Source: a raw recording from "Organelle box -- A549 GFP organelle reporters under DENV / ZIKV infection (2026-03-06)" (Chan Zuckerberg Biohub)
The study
Live A549 human lung adenocarcinoma cells, each well carrying one GFP-tagged organelle marker, are filmed in 3D on a spinning-disk confocal in uninfected, dengue-virus and Zika-virus wells. For this marker there are 9 dengue fields (well C4), 8 Zika fields (D4) and 17 uninfected fields (A4, B4).

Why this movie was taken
It is one field of the dengue well, part of a systematic collection for comparing organelles across conditions; it was not chosen for what it shows. Left: GFP-tagged ATG101, a marker for autophagosome formation sites, as a maximum projection that may not span the whole cell depth (gamma 0.7, fixed contrast; the brightest parts can saturate). Right: label-free phase reconstructed from brightfield, one plane. There are only 4 frames, at 0, 6, 12 and 18 h after the first; filming began a few hours after virus was added, exact delay and dose not given. 0.353 µm per pixel. No channel reports which cells are infected. Cells can move, divide or detach unseen between frames, and bleaching, drift and focus are uncorrected. Fields of one well may overlap and are not independent replicates.

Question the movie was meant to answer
Do the distribution and brightness of GFP-ATG101, and the shape and number of cells, change over 18 h in a dengue-infected well, and how does this compare with the Zika and uninfected wells?

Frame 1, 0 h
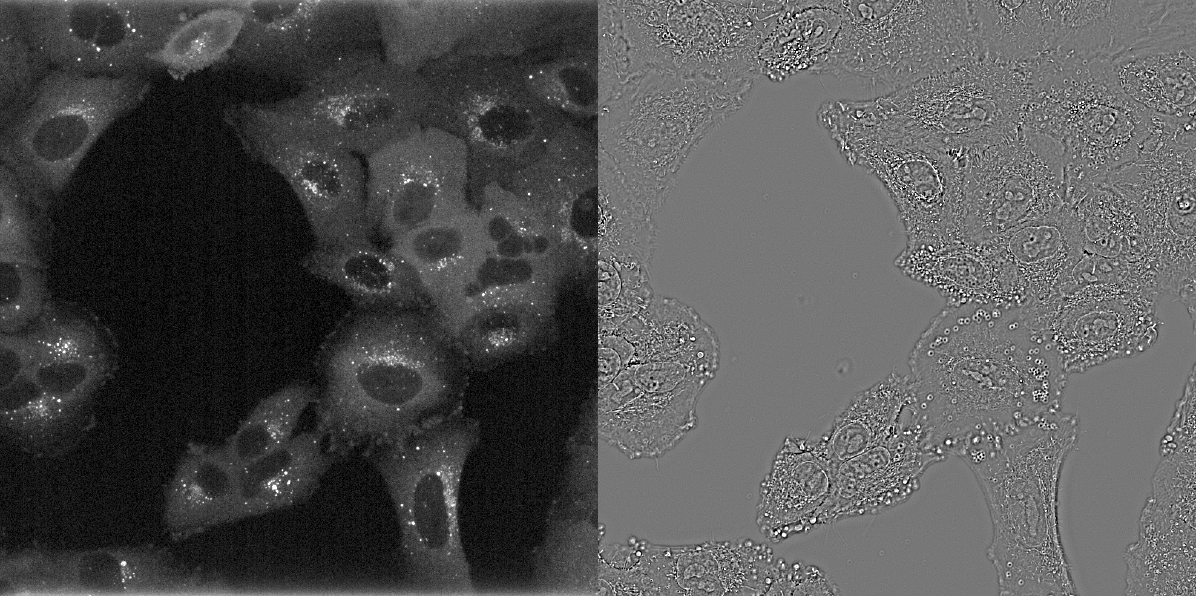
These A549 lung epithelial cells carry GFP-ATG101, a subunit of the ULK1 complex (ULK1, ATG13, FIP200, ATG101) that starts autophagy. In other work, ATG101 pairs with and stabilises ATG13. Starvation or stress gathers the complex from the cytosol into puncta on or near the ER, where it recruits the machinery that builds the autophagosome membrane. Dengue virus replicates on remodelled ER and is known to engage autophagy, including breakdown of lipid droplets, so the experiment asks whether infection changes this initiation machinery or the cells over 18 h.

At this start, hours after virus was added, most ATG101 is in the diffuse cytosolic pool, with nuclei mostly darker. Nearly every cell also has puncta, often clustered on one side of the nucleus, with others scattered. The clusters may be initiation sites, but GFP in lysosomes or autofluorescence could look similar. Differences in cytosolic brightness probably reflect uneven expression or cell thickness. One cell in the right-hand cluster has several dark compartments of unequal size, probably a fragmented or multilobed nucleus, though vacuoles are possible. Phase shows flat, attached cells in a subconfluent sheet with open gaps, and round, refractile vesicles or droplets near many margins. Widespread rounding or detachment is not evident, and no signal identifies infected cells.

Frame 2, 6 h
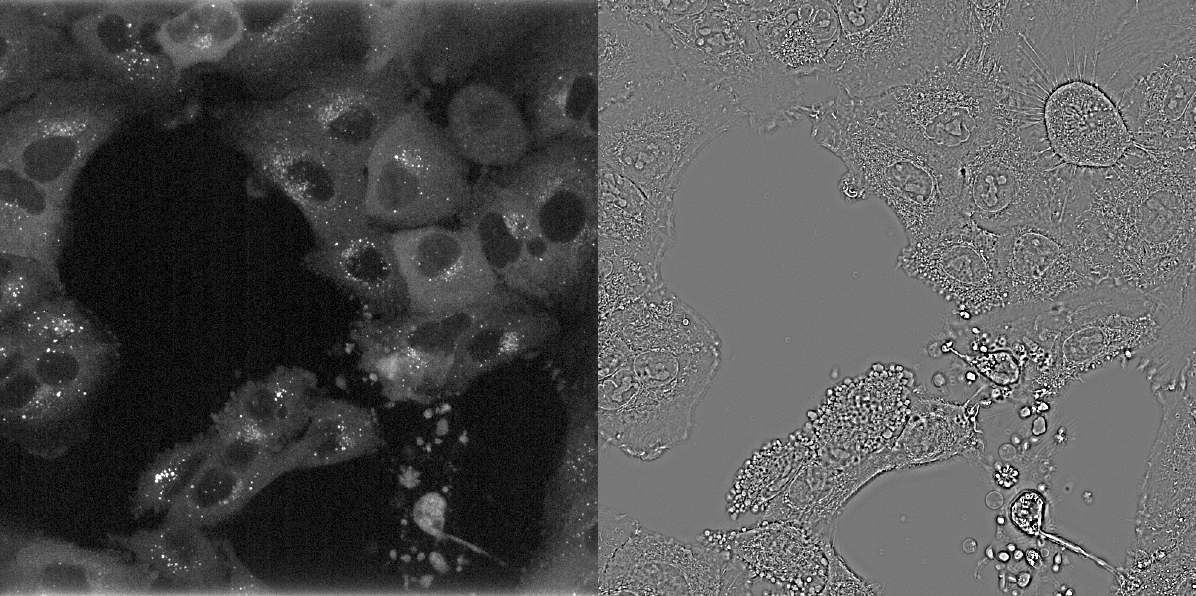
Two neighbouring cells have probably died at the lower edge of the right-hand cluster. A compact, refractile remnant now sits where the large cell was, and a shrunken body with a long tail lies in a column of vesicles along the footprint of the elongated cell below it. Most fragments retain diffuse GFP-ATG101, so they enclosed cytosol, favouring apoptosis-like blebbing over simple lysis; a few pale, swollen ones are nearly empty of it and have probably already leaked. Dengue could be the cause, but handling, imaging stress or background death remain possible, and one cell may have moved away.

Despite the deaths the sheet is already spreading: open ground falls from about 34% to 28% of the field, and the lower-left group stretches toward the dying cells, with about five nuclei where there were three, through division or joining neighbours. Two of its cells are covered in round blebs. This need not be injury, because uninfected A549 cells in the same experiment carry similar coats.

At the upper right, a cell has rounded up on radiating retraction fibres and has almost no bright ATG101 puncta, unlike its neighbours. A radial array of rods near its centre in phase resembles condensed chromosomes, so it is probably in early mitosis, although DNA is unlabelled.

Most surviving cells keep juxtanuclear puncta, and bright puncta per cell area are unchanged, so no field-wide gathering of ATG101 accompanies the deaths.

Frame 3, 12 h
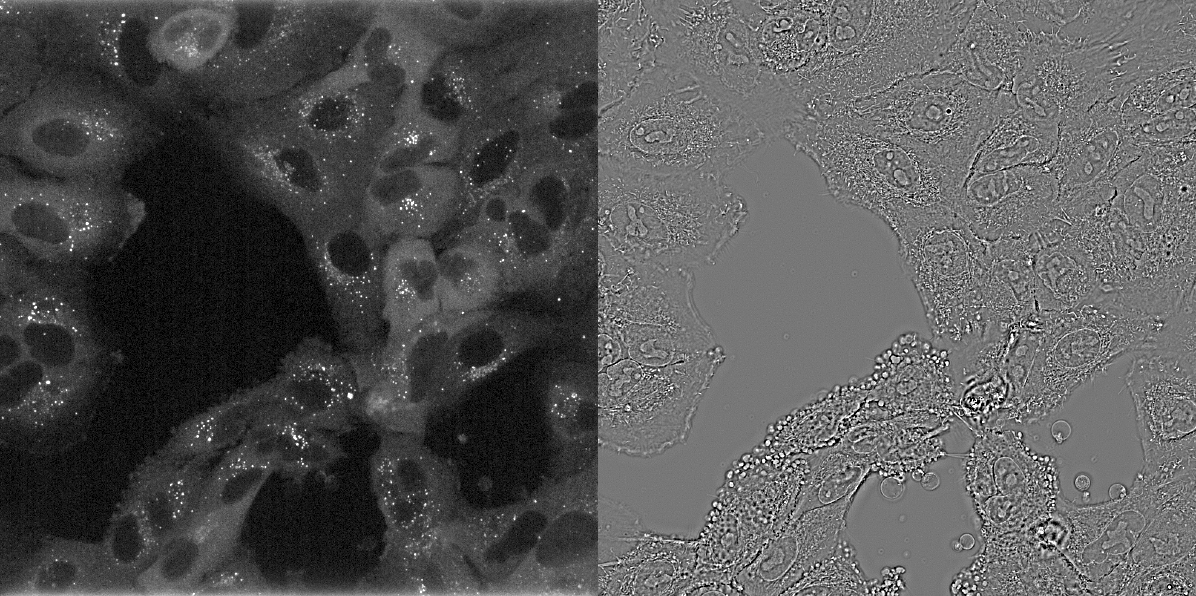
The sheet is refilling through spreading and probably division. In the right-hand cluster, the cell whose cytosolic ATG101 was brightest among its neighbours has been replaced by two smaller, touching cells, each with a nucleus and the same bright cytosol, so it has probably divided. Its neighbour above, with one nucleus before, is likewise replaced by a pair split by a dark boundary. The rounded upper-right cell is gone and flattened cells occupy its area, which favours completed mitosis over death, though its daughters cannot be traced. Open ground is down to about 20% of the field.

The lower-left group has spread until it meets the right-hand cluster, and a cell with two nuclei, or two closely apposed cells, now occupies ground where debris lay. Most fragments are gone from the gap, through detachment, drift or uptake by neighbours. The few vesicles left are mostly pale, hollow-looking and weak in GFP, probably because their membranes leaked cytosolic ATG101. The compact remnant at the cluster edge keeps most of its signal, and a second refractile remnant lies on or in cells that have moved over the debris.

The bleb-covered group has survived and spread, its vesicles now mainly lining the free edge. Its ATG101 puncta look brighter and more discrete, perhaps from more initiation or accumulation in lysosomes, but focus could contribute. Across the field, bright puncta per cell area are up by about a quarter while the diffuse pool is nearly steady; cell crowding may explain some of this rise.

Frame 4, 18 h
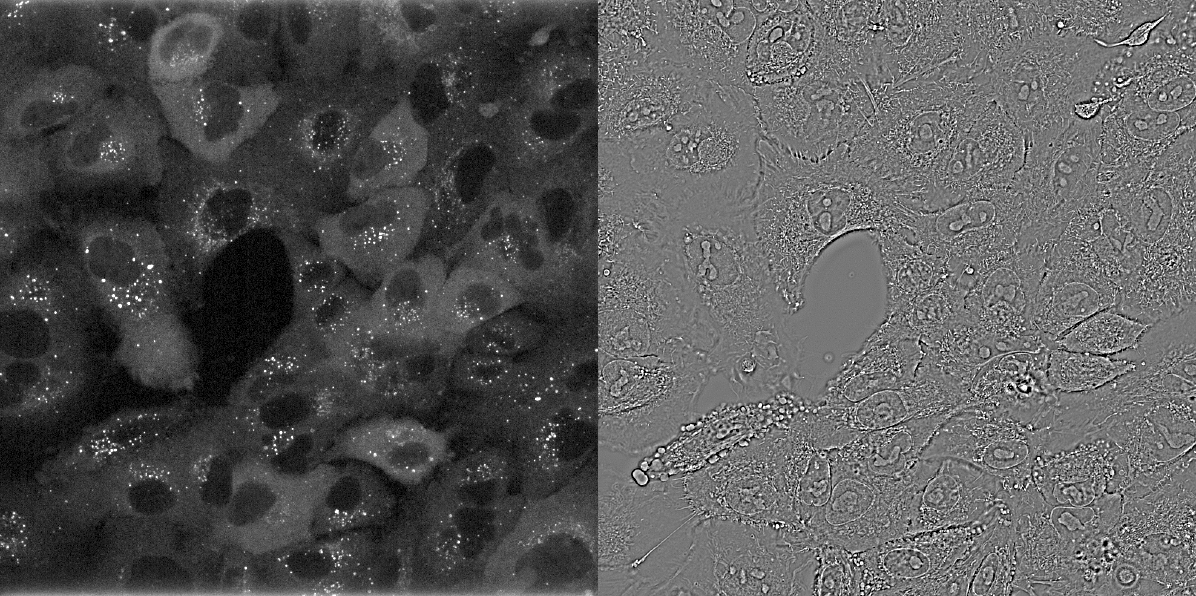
The surviving cells and their probable daughters have nearly closed the sheet, leaving only about 4% of the field open: a small oval opening and a narrow channel, with the lower gaps covered. The left-hand cell, probably the one that pushed a ruffled edge into the gap before, now sends a broad, puncta-poor process into the space, suggesting crawling by a lamella. The taut, concave upper rim could instead bear a contractile actin cable, but actin is unlabelled. Spreading, migration and division could all contribute.

Surface vesicles have disappeared from much of the lower-left group. They persist on one narrow, elongated cell beside the channel, which may be retracting, and more sparsely on some cells enclosed by neighbours, so contact alone does not remove them. The compact remnant stays refractile in phase but has lost most of its GFP-ATG101, and it now lies beside a nucleus within the sheet. It has probably leaked, or been engulfed and degraded by a neighbour. Two small refractile bodies at the upper right still hold some GFP and lie near a trail of vesicles; they may be new dying cells or settled debris.

If the left-hand cell is the same one, it keeps about 30 bright puncta, but they have enlarged, from about 1.1 to 1.8 µm² on average, though saturation and focus limit that measure. Juxtanuclear clusters elsewhere vary, and the field's density of bright puncta has not risen further. The change is therefore local rather than a sheet-wide response.

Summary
ATG101 belongs to the ULK1 complex, which moves from the cytosol to initiation sites, on or near the ER, to start autophagosomes. At 0 h these A549 cells held most GFP-ATG101 in a diffuse cytosolic pool, with puncta often clustered beside darker nuclei, in a sheet with wide gaps. By 6 h probably two cells had died below the right-hand cluster. Most of their fragments still held GFP, so they had enclosed cytosol, which favours apoptosis-like blebbing. Another cell had rounded up on retraction fibres with almost no bright puncta and possible condensed chromosomes; flattened cells occupied its place at 12 h, so it was probably dividing. At least two more cells in the right-hand cluster probably divided between 6 and 12 h. Open ground shrank throughout, from about 34% of the field to 28%, 20% and finally 4%, through spreading, migration and probably division. Juxtanuclear puncta persisted, becoming larger or brighter in some cells.

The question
Mostly answered for change in this field, only loosely for the comparison. The diffuse ATG101 pool barely changed over 18 h. Bright puncta per cell area held to 6 h, rose by about a quarter by 12 h, then held. Nuclei rose from roughly 27 to the mid-forties by eye, so crowding may explain part of that. Between 0 and 18 h bright puncta per cell area rose by about a quarter and three quarters in two Zika fields, rose slightly in one uninfected field, fell slightly in another, and stayed flat in a second, sparser dengue field. So the rise is neither shared by both dengue fields nor confined to dengue. The gaps also closed in two uninfected and two Zika fields, and bleb-coated, mitotic and multinucleated cells occur without virus. Fragmenting deaths were seen here and in one Zika field but not clearly in the two uninfected fields, too few to attribute to infection. With one or two fields per well and no infection marker, no change can be assigned to dengue.

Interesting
1. Surface vesicles line free edges at 0 and 12 h, coat two whole cells at 6 h, and are mostly gone by 18 h; the group survived. An uninfected cell also lost its coat as it flattened, but other enclosed cells keep theirs. This could be reversible blebbing of poorly spread cells. Confidence is moderate for the pattern, low for the mechanism. Film with membrane, lipid-droplet and annexin V dyes, with and without a ROCK inhibitor.

2. A right-hand cell with several unequal dark compartments at 0 h probably persists, since similar lobed or multiple nuclei lie nearby through 18 h. This could be a polyploid or micronucleated cell tolerating an abnormal nucleus. Similar nuclei in uninfected fields make a virus effect unnecessary. Confidence is moderate. Use a DNA dye, a lamin marker and frequent imaging.

3. The left-hand cell, if it is the same one, keeps about 30 bright puncta from 12 to 18 h, but their mean area grows from about 1.1 to 1.8 µm². These may be initiation sites, or ATG101 held in lysosomes. Confidence is low. Image with FIP200, LC3 and LAMP1, add bafilomycin, and stain dengue NS3 or dsRNA to ask whether such cells are infected.

